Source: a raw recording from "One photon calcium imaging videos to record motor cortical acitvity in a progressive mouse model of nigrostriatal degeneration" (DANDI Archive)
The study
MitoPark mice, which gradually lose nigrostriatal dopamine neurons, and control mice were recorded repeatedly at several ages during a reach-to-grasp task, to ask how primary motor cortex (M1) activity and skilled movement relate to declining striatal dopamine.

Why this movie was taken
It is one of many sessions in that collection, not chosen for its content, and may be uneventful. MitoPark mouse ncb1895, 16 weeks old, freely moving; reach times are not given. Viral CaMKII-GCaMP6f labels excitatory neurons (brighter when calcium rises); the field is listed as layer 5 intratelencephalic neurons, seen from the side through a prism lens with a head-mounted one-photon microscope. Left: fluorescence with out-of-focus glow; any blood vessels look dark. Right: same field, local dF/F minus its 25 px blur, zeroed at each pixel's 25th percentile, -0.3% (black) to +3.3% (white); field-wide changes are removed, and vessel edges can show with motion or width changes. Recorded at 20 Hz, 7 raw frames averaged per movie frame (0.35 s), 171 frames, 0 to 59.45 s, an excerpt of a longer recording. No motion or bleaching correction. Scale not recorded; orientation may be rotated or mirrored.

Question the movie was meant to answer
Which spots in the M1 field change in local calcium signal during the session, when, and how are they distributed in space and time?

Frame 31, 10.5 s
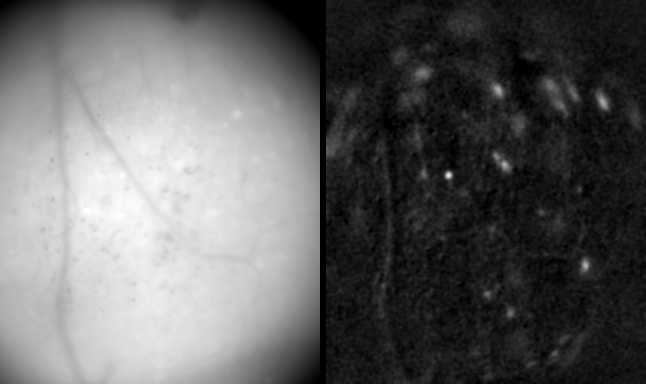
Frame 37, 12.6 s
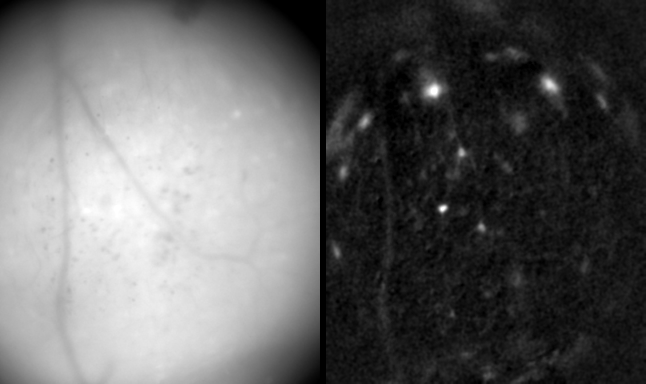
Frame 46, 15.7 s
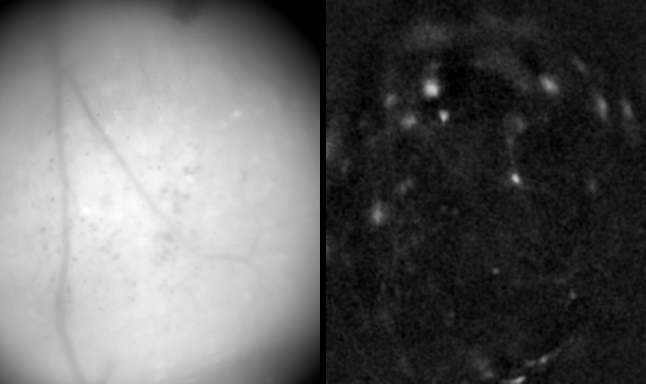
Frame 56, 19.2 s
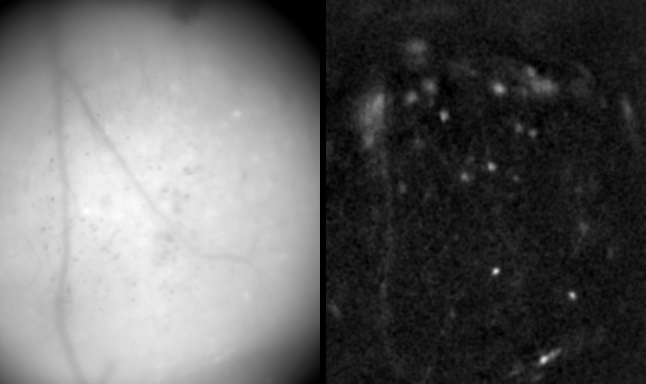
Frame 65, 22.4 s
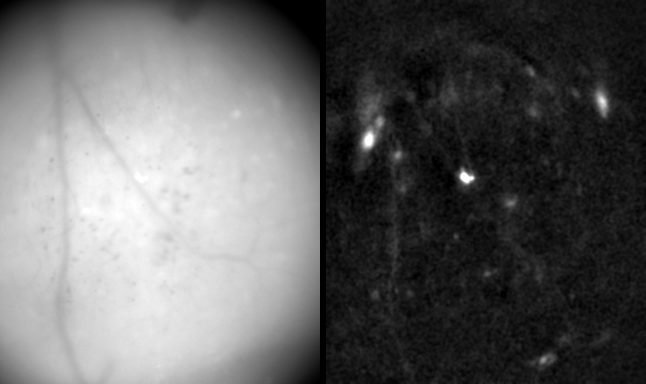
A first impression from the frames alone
Deeper cells fire with a process that leads to a broad pial spot already active beforehand. Seen: at 15.7 s the newly active cell's process runs up to a hazy spot that had held about the same place since roughly 10.5 s. At 54.6 s the tapered cell's process meets a broad spot that was already stronger than the soma at 54.2 s. At 12.6 s a tapered cell's process heads toward the junction cell, which had been climbing since 11.2 s. The notes treat these spots one by one and favour separate out-of-focus cells; the repeated order, pial spot first and deeper soma later, is not discussed. Inference: the spots could be apical tuft or trunk calcium preceding the somatic burst, or superficial cells driving deeper cells in the same column. Chance is a real alternative, because the pial side is crowded. The 22 s burst runs the other way: its process points toward a cell that becomes strong only at 23.4 s.

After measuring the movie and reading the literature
Pial spots before deep firing: link not shown
In two of three cases a bright spot nearer the brain surface was active before a deeper cell fired, but there the cell's thin process points past the spot, and in the one case where the process does reach the spot the two brightened in the same 0.35 s frame, so in none of the three is the spot shown to be both linked and first.

The tests the claim most needs could not be run: demixed 20 Hz traces, the whole session, and proof that a process and a spot belong to one cell. Automatic detection of processes also failed its own control. What follows concerns three named events in one clip of one mouse.

The claim is that deeper motor cortex cells fire after a spot at the pial end of their own process. That needs both a link and an order. The order is seen in 2 of 3 events, the link in 1 of 3, and both together in 0 of 3.

All three cells and their processes are real. Before the 12.6 s cell, the bright 'junction' cell does rise 1.4 s earlier. But the process, followed to 13 px below that cell's height and then extended, passes 12 px to its right. My earlier 16 px came from one stray point. Before the 15.7 s cell, the haze is active but already fading; the process passes 12 px to its left. These misses are only some 4-6 px beyond the spot edges, so a bend in the unseen part could still join them.

The 54.6 s cell's process does reach its spot. Both start in the same frame, 156, with or without the background subtraction. The spot reaches half its rise two frames before the soma, which counts towards a dendritic lead, but the soma's longer climb is enough to give that lag. The spot then fades while the soma rises further. That suits a distal dendrite losing signal, as known for layer 5 in visual cortex (PMC6974354), or a different cell.

Is it chance? Spots as active as those before A and B lie within 12 px of 13% and 24% of random pial samples; both together would be uncommon, yet these were chosen by eye from about 150 onsets. In eight events from six cells, off-axis places were as bright or brighter in 40% of comparisons, against 50% by chance; the 12.6 s event ranked first of seven. Over 132 onsets no axial lead appeared here, nor in five other movies, but added test signals showed that this measure would miss a lead confined to a minority of cells.

One-photon imaging without depth sectioning projects cells at different depths onto one plane, so it could by itself create A and B. Averaging seven frames hides sub-0.35 s order in C. The 60 s excerpt limits repeats.

Conclusion: a linked pial-first sequence is not shown in any of the three events. Coincidence for A and B is inferred, not proved; mechanism is untested. The source study's passages that I read do not treat this timing (PMC13252005).

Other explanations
1. Apical trunk or tuft calcium precedes the soma: about 5%. For: C's continuous process; at frame 156 the spot has 53% of its peak and the soma 18%. Against: shared onset frame; the soma climbs longer, which alone delays its half-rise; 0 of 3 events are both linked and earlier.
2. Superficial cell drives a deeper cell in the same column: about 5%. For: J leads A by 1.4 s and was the brightest of 7 compared points. Against: the process misses J by 12 px; J recurs near frames 14 and 109 by the onset detector with no A event within 2-6 frames; no axial lead across 132 onsets. Connectivity is untested.
3. For C only, the spot is its own distal trunk or tuft, co-active: about 55%, compatible with the best explanation. For: process reaches it, same onset. Against: the spot falls to 1.0% while the soma reaches 8.1%; soma rise at frame 152 (0.99%) has no spot counterpart (-0.08%); whole-clip r=0.60. A second cell on the line fits these too.
4. Shared drive: many cells brighten near frames 156-158. It fits C and C2 and needs no direct link.
5. Processing or motion makes the order: about 5%. Order survives without blur subtraction and motion is small. The blur may cause the below-control axial signal; this was not tested.

The automatic onset detector scored C as spot-first (154 then 157), because its 6-frame hold-off after frame 151 blocked an earlier soma onset; frame values show both rising at 156. For C2, one onset of three coincided within one frame with its spot and none followed it by 2-6 frames; D had 0 of 2 and F 0 of 5 preceded, with presumed end points for C2, D and F.

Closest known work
PMC6974354 (opened, passages), the nearest: two-photon soma, trunk and tuft GCaMP in V1 layer 5. Same: highly correlated compartments; about 40% of somatic events weaken below detection towards the tuft, which fits C. Different: V1, confirmed continuity, different optics. Left as new: nothing established; only whether C's spot leads by less than a frame.
PMC13537764 (opened, passages): tuft and soma populations of layer 5 ET cells in frontal cortex; tuft onset locked to the GO cue, soma timing more variable. Different: separate populations, cued licking task.
PMC6448874 (opened, passages): miniature one-photon microscopes lack optical sectioning and suffer out-of-focus contamination. Same problem as the A and B spots; visual cortex, different question.
PMC13252005 (opened, passages): source study; no such analysis in passages read.

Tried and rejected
Automatic process detection failed: upward hits against downward false hits were 4 v 4, 2 v 4, 0 v 2, 3 v 6, 0 v 2, 0 v 1, so lags for every soma with a process were not measured. Path tracing for A was rejected as captured by J's brightening. The first A line fit was replaced. C's half-rise lag was not taken as order because onset is shared. A's later onsets (frames 156, 162) were discounted as probable spill from C, 9 px away. Scattered nominal results in wedges were not followed up because many were tested: pre-onset off-axis p=0.015 (20-week movie, left far) and p=0.000 (control 16238327, right near), and pre-onset near axis p=0.035 (16238359, n=7), the last in the claim's direction but near the soma. Not run: CNMF-E demixing, 20 Hz order, whole-session repeats, two-photon continuity; the raw recording is not available here. First script failed on a missing module.

